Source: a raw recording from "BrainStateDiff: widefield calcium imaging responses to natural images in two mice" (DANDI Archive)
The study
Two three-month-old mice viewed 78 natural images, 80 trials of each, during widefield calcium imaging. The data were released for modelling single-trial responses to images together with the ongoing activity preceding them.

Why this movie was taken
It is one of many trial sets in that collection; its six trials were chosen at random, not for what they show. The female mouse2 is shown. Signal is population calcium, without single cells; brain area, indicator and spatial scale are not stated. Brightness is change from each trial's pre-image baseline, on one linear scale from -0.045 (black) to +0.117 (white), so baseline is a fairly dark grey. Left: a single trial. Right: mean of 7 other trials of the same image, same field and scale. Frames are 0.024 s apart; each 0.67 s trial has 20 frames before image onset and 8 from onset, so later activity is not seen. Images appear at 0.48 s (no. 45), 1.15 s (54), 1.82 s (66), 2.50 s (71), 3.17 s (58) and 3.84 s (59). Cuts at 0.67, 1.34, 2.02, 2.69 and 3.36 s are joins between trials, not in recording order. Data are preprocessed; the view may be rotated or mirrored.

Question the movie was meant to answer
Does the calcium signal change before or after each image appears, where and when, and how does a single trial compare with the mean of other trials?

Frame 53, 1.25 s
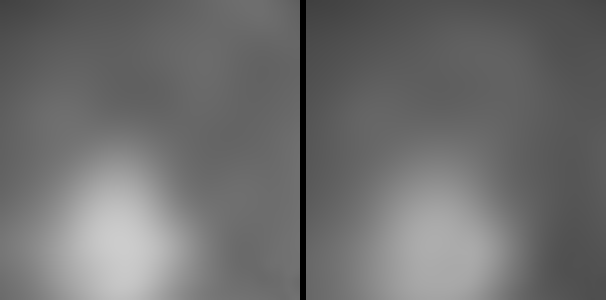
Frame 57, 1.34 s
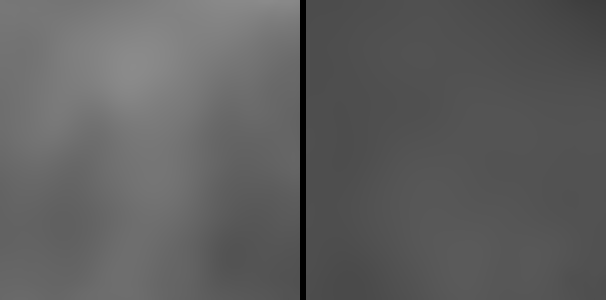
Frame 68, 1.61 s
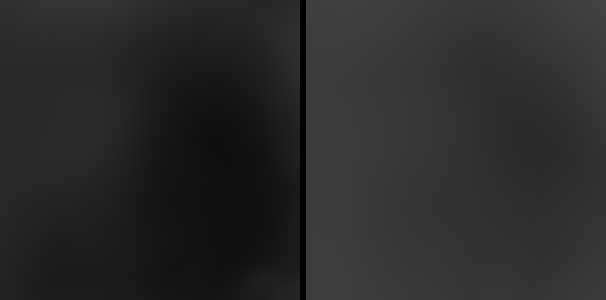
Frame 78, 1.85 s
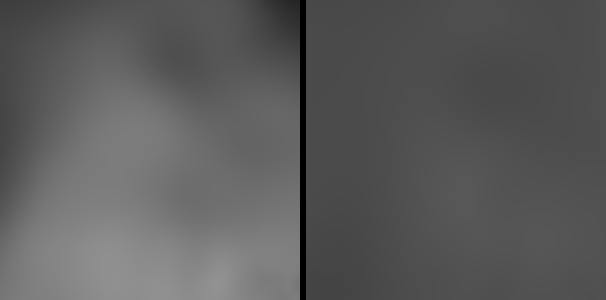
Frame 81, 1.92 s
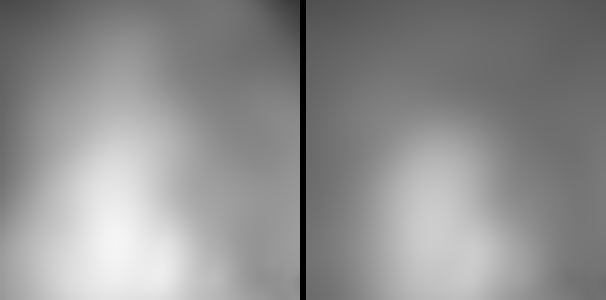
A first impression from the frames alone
Deep quiet phase and rebound surge, repeating at roughly 3.5 to 4 per second, before an image. Frames: tissue activity rises at 1.49 s, falls almost everywhere to the display floor by about 1.66 to 1.70 s, then returns as a broad surge by 1.78 to 1.85 s, as large as a modest visual response. One flank goes quiet first (1.54 to 1.61 s) and one side recovers first, so this is not a uniform brightness change. The seven-trial mean shows only a shallow dip. Known: 3 to 5 Hz membrane-potential rhythms occur in mouse visual cortex. Inference: this may be their population form, with synchronised silence followed by recurrent recruitment. Only about two cycles are visible, and the falls are fast for calcium clearance, so movement or incomplete haemodynamic correction remains possible.

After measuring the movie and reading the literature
Brief cortical activity dip and rebound before image
In one of this movie's six trials, calcium signal across the whole imaged field of a mouse's brain fell and bounced back before a picture appeared, a swing as big as the response to the picture, but tests of this trial gave no support for a rhythm and its cause could not be tested.

The tests that would show a cause cannot be run: there is no calcium-independent channel, movement, pupil, running or electrical record. The test of rhythm could be run, and came out against it.

What is seen is a large swing in one trial. Before image 66 the field-mean signal went from +0.020 at -0.34 s to -0.039 at -0.14 s and back to +0.016 by -0.05 s. The rebound, 0.055, equals that trial's response to the image, 0.056, and exceeds the seven-trial mean response, 0.043. A quarter of the field reached the display floor, so depth is a minimum. It is 80% a uniform change, but the right flank falls first and the lower right recovers first, over tens of milliseconds.

Such large dip-rebounds occur in 3 of 36 trials: two of 18 in this mouse, both in this movie, and one of 18 in the other mouse.

The rhythm is not supported. Trial 3 is best fitted at 2 Hz, and only part of the field prefers about 4 Hz. Random traces of the same smoothness fit 3-5 Hz as well 72% of the time; for trial 5, the most rhythmic-looking, 16%. Twelve of 36 trials peak at 3-5 Hz, exactly the share random traces give. A window of 0.48 s holds at most two cycles, so excerpting alone can suggest a beat. 'Silence' is also not shown, because zero is each trial's own average.

The best account, inferred, is an occasional fluctuation of ongoing cortical activity not locked to the image: reference averages stay nearly flat before onset. Movement or illumination remains possible. The change is mostly uniform, and its fine structure is like that of a true response; against it, dip and rebound do not share one fixed fine pattern (r 0.00), a weak test in smooth data. Upstream filtering is undocumented.

One hint remains. Both large events in this mouse rebound first at lower right (maps correlate 0.66), whereas the image response starts lower left in 15 of 18 trials. But only two of five rises above 0.02 start there, so this may be chance.

Ordinary ongoing activity of this kind is published. The nearest paper opened is PMC6510533: large ongoing calcium and voltage fluctuations, 2-7 Hz included, add to single-trial visual responses in mice. PMC7758730 reports global 3-6 Hz calcium fluctuations before stimuli. The record itself reports no such event and no paper was found. Nothing new is established here.

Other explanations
(1) A true 3-5 Hz bout (subset of the above): about 15%, lowered. For: cycle intervals; trial 5 fits 3.5 Hz with R2 0.90. Against: trial 3 P 0.72, trial 5 P 0.16, mouse1 event P 0.93 against smoothness-matched random traces, before correcting for 36 trials; mean R2 at 3-5 Hz 0.295 (mouse2) and 0.259 (mouse1) against 0.28-0.37 in red noise. (2) Movement or illumination: about 15%. For: 80% uniform, no reference channel; fine structure in the dip and rebound change relative to their size (0.014, 0.021) is about that of the image response (0.020), so it does not separate them. Against: one fixed pattern moving out and back would give opposite fine patterns in dip and rebound; their correlation is 0.00, a weak test in data this smooth; ordered spread. (3) Blood, pulse or breathing: about 8%. Against: 0.055 rise in about 0.1 s is fast for blood volume (knowledge); most mouse2 trials are flat. (4) Interictal-like GCaMP event (PMC5604087, abstract only): about 4%; published events exceed 10%, this one is about as large as a visual response. (5) Previous-image response: about 3%; reference means flat. Fast fall does not exclude calcium: apparent decay 63 ms if the floor is -0.045, 167 ms if -0.08, 277 ms if -0.12.

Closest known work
Nearest: PMC6510533 (opened, passages read): widefield voltage and calcium imaging in mice; large bilateral ongoing fluctuations, 2-7 Hz included, explain much single-trial variance and add to visual responses. Same: large multi-area pre-stimulus calcium fluctuation with an evoked response on top. Differs: task, two hemispheres; no single dip described in what I read. PMC7758730 (opened, passages read): global pre-stimulus 3-6 Hz widefield calcium fluctuations in less engaged mice, haemodynamic-corrected and checked with electrophysiology. Differs: many-trial statistics; our trial shows no demonstrable rhythm. PMC12894671 (opened, passages read): spontaneous and evoked 5-Hz bouts in V1 and retrosplenial voltage imaging; differs in indicator, frequency and duration (spontaneous median 540 ms). PMC9376099 (opened, passages read): visually evoked 3-6 Hz LFP waves; differs in being evoked. Abstract only: PMC8018737, PMC5604087. Einstein et al. 2017 seen only as a citation. Left as new: nothing established; only a two-trial hint of a shared entry corner.

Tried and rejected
Splice or repeated frames: none within the trial; the cut is at frame 57. Projection and averaging: the left panel is a single trial, so averaging did not create the swing; enlargement cannot. Display clipping hides, not makes, depth. Baseline subtraction sets where zero lies and can make a dip look like silence. Excerpting to 20 pre-image frames makes about two humps look periodic. Undocumented upstream filtering could smooth or ring; not excluded, though most trials are flat. Earlier reading withdrawn: low fine-structure contrast in dip frames does not argue against movement, because change maps have contrast similar to the image response. Anticipation: reference means flat; single and reference pre-image traces do not agree (median r -0.25, range -0.93 to 0.85), though trial 3 itself correlates 0.43. Replay of the image response: rebound-response map r 0.60 (trial 3), 0.34 (trial 5), only partial. Effect on the next response: pre-image range versus evoked excess r 0.33 (mouse2), -0.04 (mouse1), no conclusion. Mouse1 entry maps were not compared as anatomy, since view orientation may differ. Positive control: the image response is detected by the same measures in nearly all trials; 1 of 36 shows none. Two scripts failed on array shape and were rerun.

